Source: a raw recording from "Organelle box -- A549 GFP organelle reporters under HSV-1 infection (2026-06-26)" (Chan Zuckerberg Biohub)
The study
Live human lung adenocarcinoma A549 cells, each well carrying one GFP-tagged organelle marker, are left uninfected or infected with mCherry-tagged herpes simplex virus 1 at MOI 3 and imaged on a spinning-disk confocal. For this marker there are 9 control fields and 32 infected fields.

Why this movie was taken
It is one of many fields collected to follow organelle reporters with and without infection; nobody chose it for what it shows. Four panels of one field: top left, GFP-tagged G3BP1 (a marker for stress granules), a maximum projection that may not span the cells' whole depth; top right, label-free phase, one plane; bottom left, the virus's mCherry channel, one plane (no virus was added to this well); bottom right, Hoechst (DNA), one plane. Seven frames, at 0, 3, 6, 9, 12, 15 and 18 h after virus was added to the infected wells. 0.352 µm per pixel. Fluorescence is reduced in size and shown at fixed contrast with gamma 0.7; the brightest parts can saturate. Bleaching, drift and focus are uncorrected. Cells can move, divide or detach unseen between frames. Fields of one well may overlap.

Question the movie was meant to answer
Without virus, how do the G3BP1 signal, the cells and their nuclei look over 18 h, and does anything change, as a comparison for infected wells?

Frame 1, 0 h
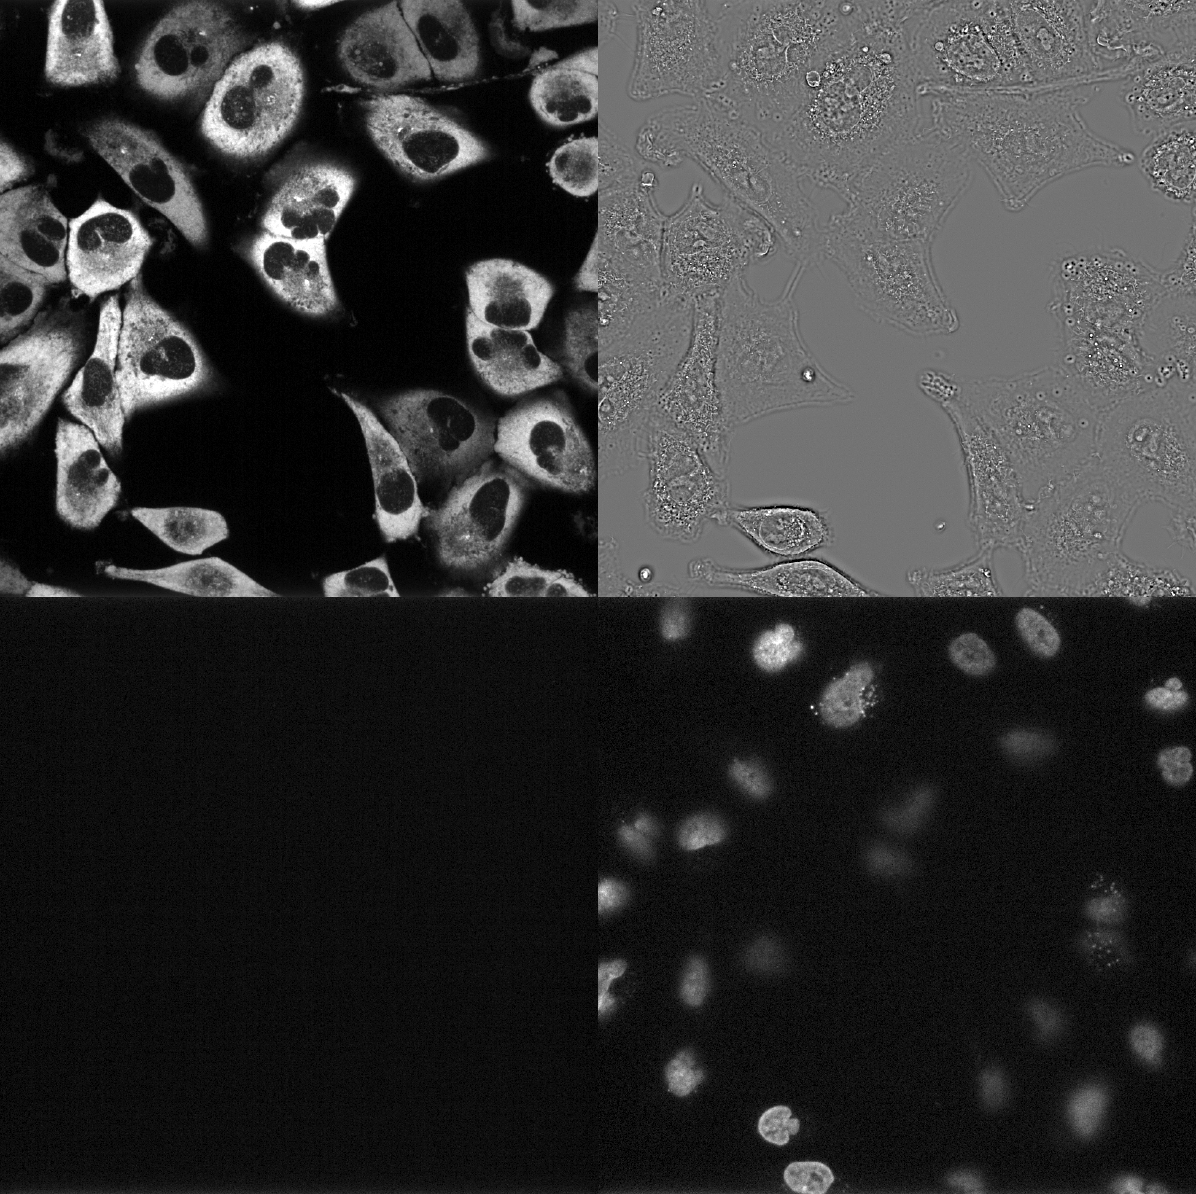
These A549 lung carcinoma cells are translating and largely unstressed, as far as G3BP1 can tell. G3BP1 is an RNA-binding protein that stays dispersed in the cytoplasm while ribosomes occupy most mRNA. When initiation stalls, for example after PKR senses viral double-stranded RNA and phosphorylates eIF2α, the mRNA released from polysomes binds G3BP1 and they condense into stress granules. HSV-1 is known from other work to counter this pathway, through US11, ICP34.5 and the vhs RNase (PMC6821131), so these virus-free cells show how much granule formation arises from culture and imaging alone.

At 0 h, G3BP1 fills the cytoplasm almost evenly and is largely excluded from nuclei. Many cells, including the touching pair in mid-field, hold one or a few small bright foci, often near the nucleus; these could be sparse granules or local accumulations, but no cell shows a widespread granule response. Reporter level varies between cells, probably reflecting expression and cell thickness.

The cells are spread and subconfluent, with cell-free gaps to move or divide into. Many nuclei are lobed or fragmented-looking, in both the G3BP1 voids and Hoechst, which suggests pre-existing nuclear irregularity, perhaps from faulty divisions, rather than infection. Hoechst specks beside some nuclei may be dye in lysosomes or stray DNA. The mCherry channel is empty, as expected without virus.

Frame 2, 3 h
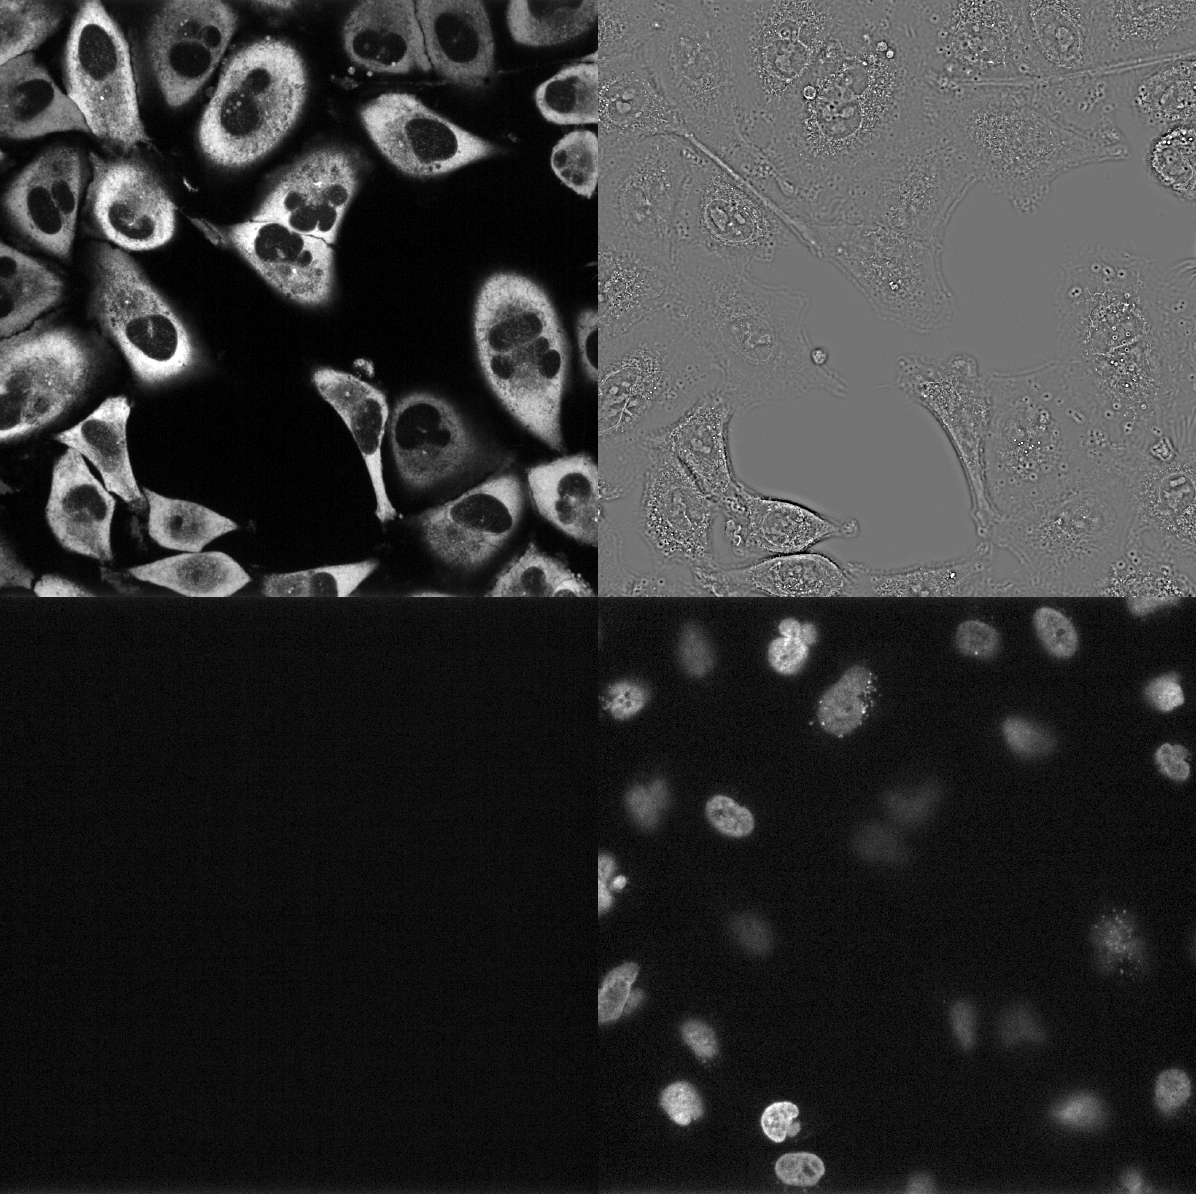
The cells remain unstressed by G3BP1's measure while they migrate and reshape. The reporter stays diffuse through the cytoplasm and out of nuclei, so three hours of culture and imaging have not triggered a widespread granule response. The mid-field pair still carries foci beside its lobed nuclei, and many other cells hold one or a few, often in a similar place. That persistence and position fit long-lived accumulations, perhaps near the centrosome, better than an acute granule response, though the foci could have turned over between frames.

The clearest change is in the touching pair at the right: the boundary and notch between them are gone, and one elongated cytoplasm now surrounds both sets of nuclear lobes. They may be sisters whose cytokinesis failed and regressed, or neighbours that fused; overlap is less likely given the smooth shared outline. Either way it happened without virus, so multinucleation alone will not identify HSV-1 infection. Around the central gap, cells change shape and position, with one small cell extending a pointed protrusion into it.

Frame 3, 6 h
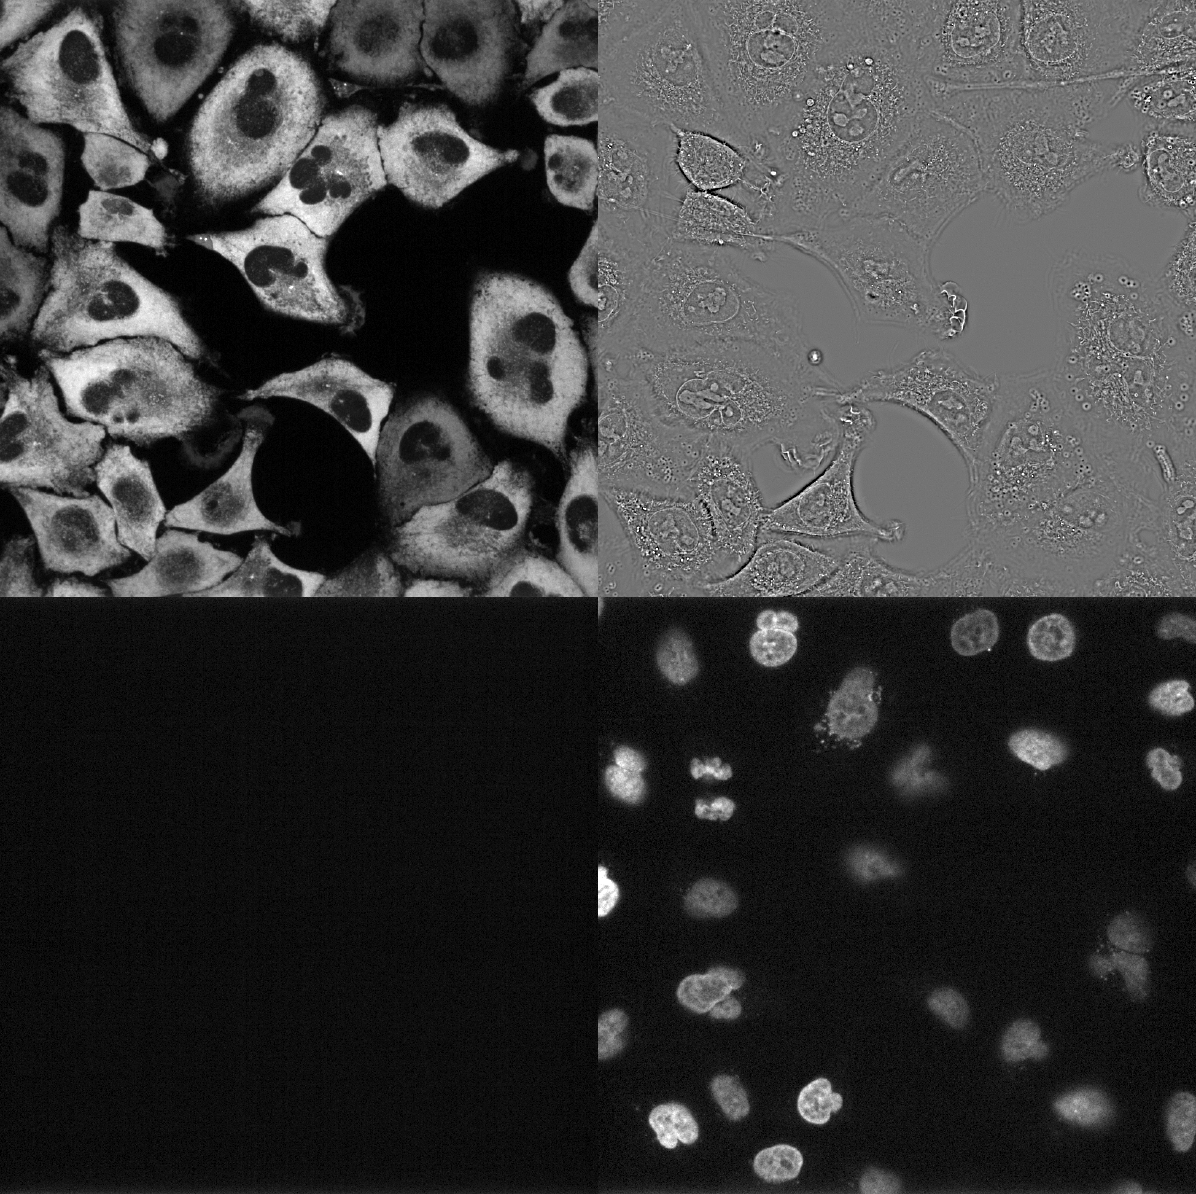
One cell has divided while the population keeps migrating and translating. At upper left, the bright cell of 3 h, which was still flat with an indented interphase nucleus, is replaced by two small, compact neighbours, so it has gone through nearly all of mitosis within 3 h. Their Hoechst signal forms two parallel, lumpy, bar-like masses, so this is late telophase or just after, with the chromatin not yet decondensed. G3BP1 is only weakly excluded there, probably because the nuclei are small and newly re-enclosed. A clear boundary already separates the two, and no granules appear in either, so this mitosis left no lasting G3BP1 condensation.

Cells are also spreading into the gaps. The lower cell of the mid-field pair extends a ruffled protrusion, and cells beside the lower gap have smooth concave edges, probably contractile actin arcs strung between adhesions. The pair keeps its juxtanuclear foci, further evidence that these are long-lived. The multinucleate cell at right remains one cytoplasm, so its merger appears stable. mCherry stays empty.

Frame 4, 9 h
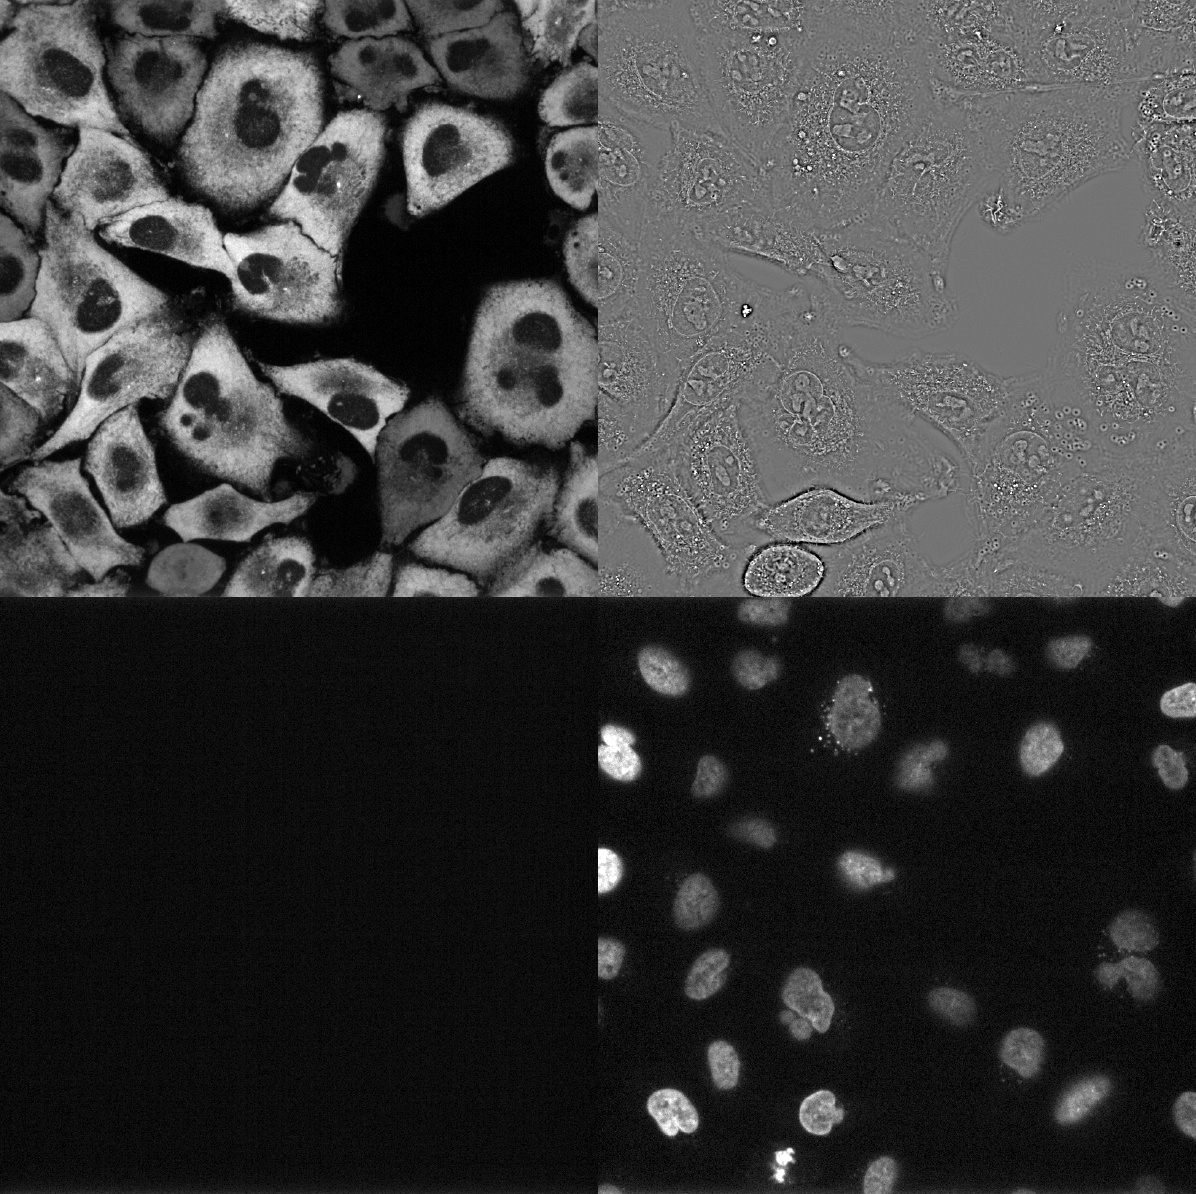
Several cells have apparently divided unseen since 6 h, so the population is cycling faster than its visible mitotic figures suggest. Along the upper edge, three dim-reporter cells are each replaced by two smaller neighbours across a new boundary, at the mother's G3BP1 level. One mother carried a large round nucleus with two satellite nuclei, about 350 µm² together; its likely daughters each show one nucleus of at least 190 µm², so mitosis probably repackaged the satellites. Another daughter has two separate nuclei. Dim cells arriving from outside the field are a less likely explanation.

At the bottom edge a cell has rounded up, its Hoechst signal a compact, very bright, irregular mass, and G3BP1 fills it with no nuclear void, as expected once the envelope breaks down. It is probably in prometaphase or metaphase, and mitotic entry has not condensed G3BP1 into visible granules.

The two daughters from 6 h have spread and decondensed their chromatin, with G3BP1 exclusion clear in the lower but weak in the upper, perhaps because cytoplasm overlies its nucleus. The cell with a large lobed nucleus and small satellite nuclei has crawled into the gap, carrying them all with it. The mid-field pair keeps its foci, fainter in the lower cell. No widespread granule response appears.

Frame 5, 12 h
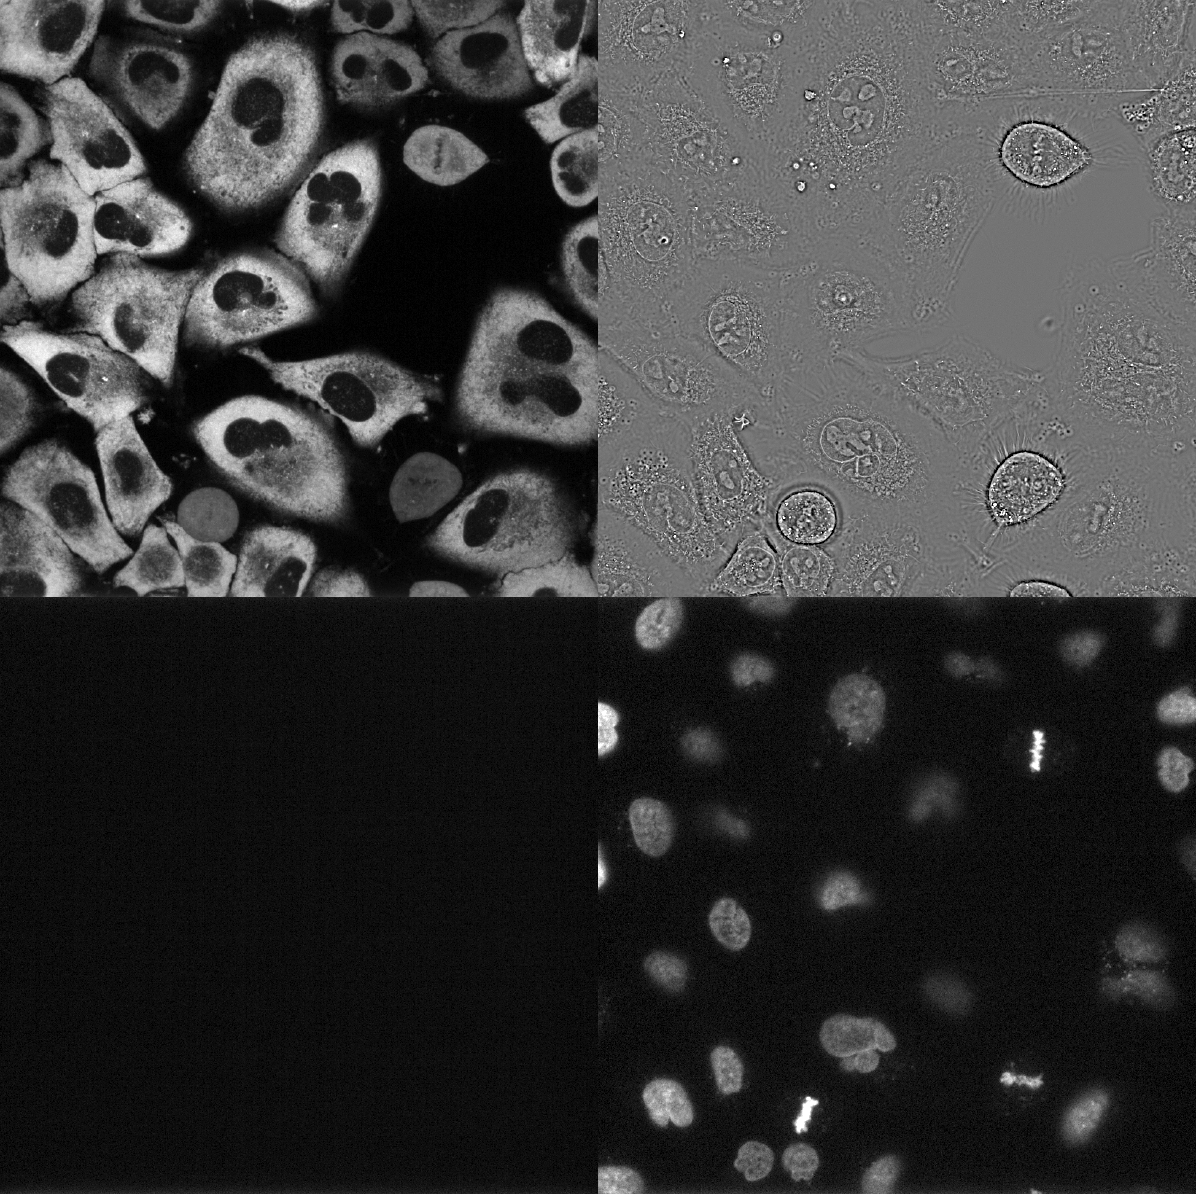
Cell division continues, and more of it is caught in the act: the mitotic cell of 9 h has been replaced by two small neighbours with separate round nuclei, almost certainly its daughters, and three more cells are in metaphase. Each has rounded and aligned its chromosomes into one compact Hoechst plate, and in phase two are fringed by fine processes, probably retraction fibres that keep them anchored. Two probably came from cells with indented or lobed nuclei, one of them with a small satellite nucleus, so irregular interphase nuclei can still assemble a single plate. A fourth rounded cell at the bottom edge cannot be staged.

G3BP1 stays diffuse in all three, with a dark bar where chromosomes exclude it. All three are dimmer than their likely precursors at 9 h, by roughly a quarter to two-fifths, perhaps because G3BP1 mixes into the former nuclear volume, though rounding also changes what the projection captures. The lower-right cell was already dim before it rounded. This clustering may be chance or partial synchrony. Since HSV-1 also rounds cells, Hoechst plates help separate mitosis from cytopathic rounding. Elsewhere, juxtanuclear foci persist without widespread granules.

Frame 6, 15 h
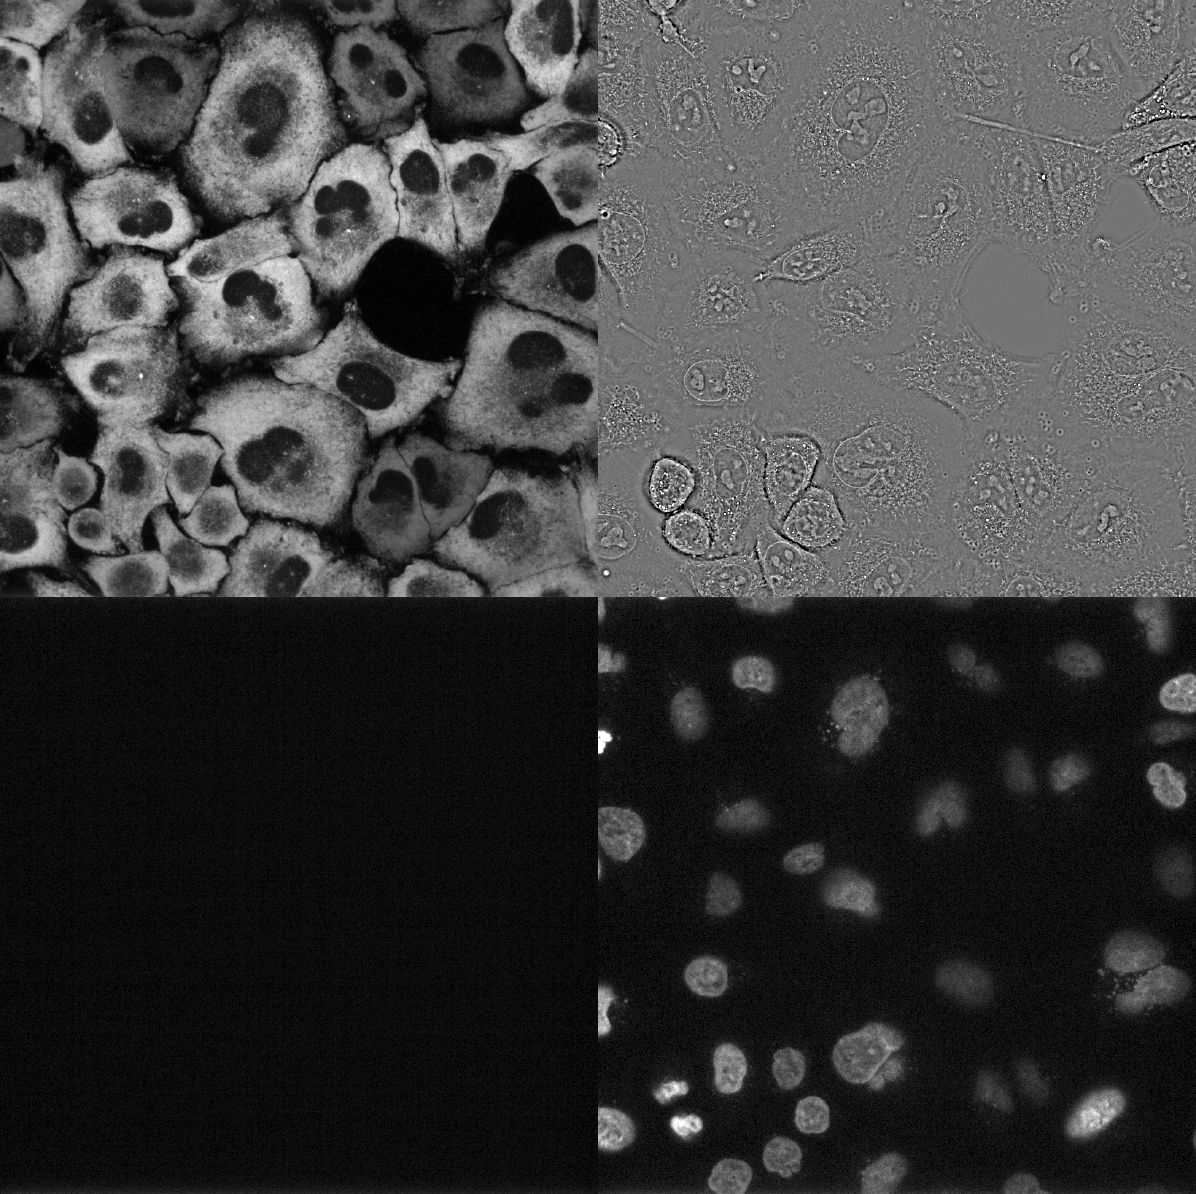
All three metaphase cells of 12 h have now apparently completed division: each has been replaced by two neighbours with separate nuclei and a clear boundary. A further pair at lower left is only just finishing. Its cells are small and round, with compact, very bright Hoechst masses that suggest telophase or very early G1. Another rounded cell with bright chromatin sits at the left edge, so division continues without virus.

Several daughters by the gap and at lower right already have notched or lobed nuclei, so irregular nuclei can form again soon after a single plate. G3BP1 voids are sharp in these spread daughters but hazy in compact ones, as expected if overlying cytoplasm blurs them. Each daughter pair from the 12 h plates has returned to about its mother's interphase brightness, so mitotic dimming is temporary and probably reflects mixing or rounding. The lower-right pair is dim because its mother was dim in every earlier frame, which points to a stable, inherited low reporter content.

Daughters and spreading neighbours have nearly closed the gap, leaving a smooth-rimmed hole of about 1,300 µm², against 7,800 µm² at 12 h. Juxtanuclear foci persist, still without widespread granules.

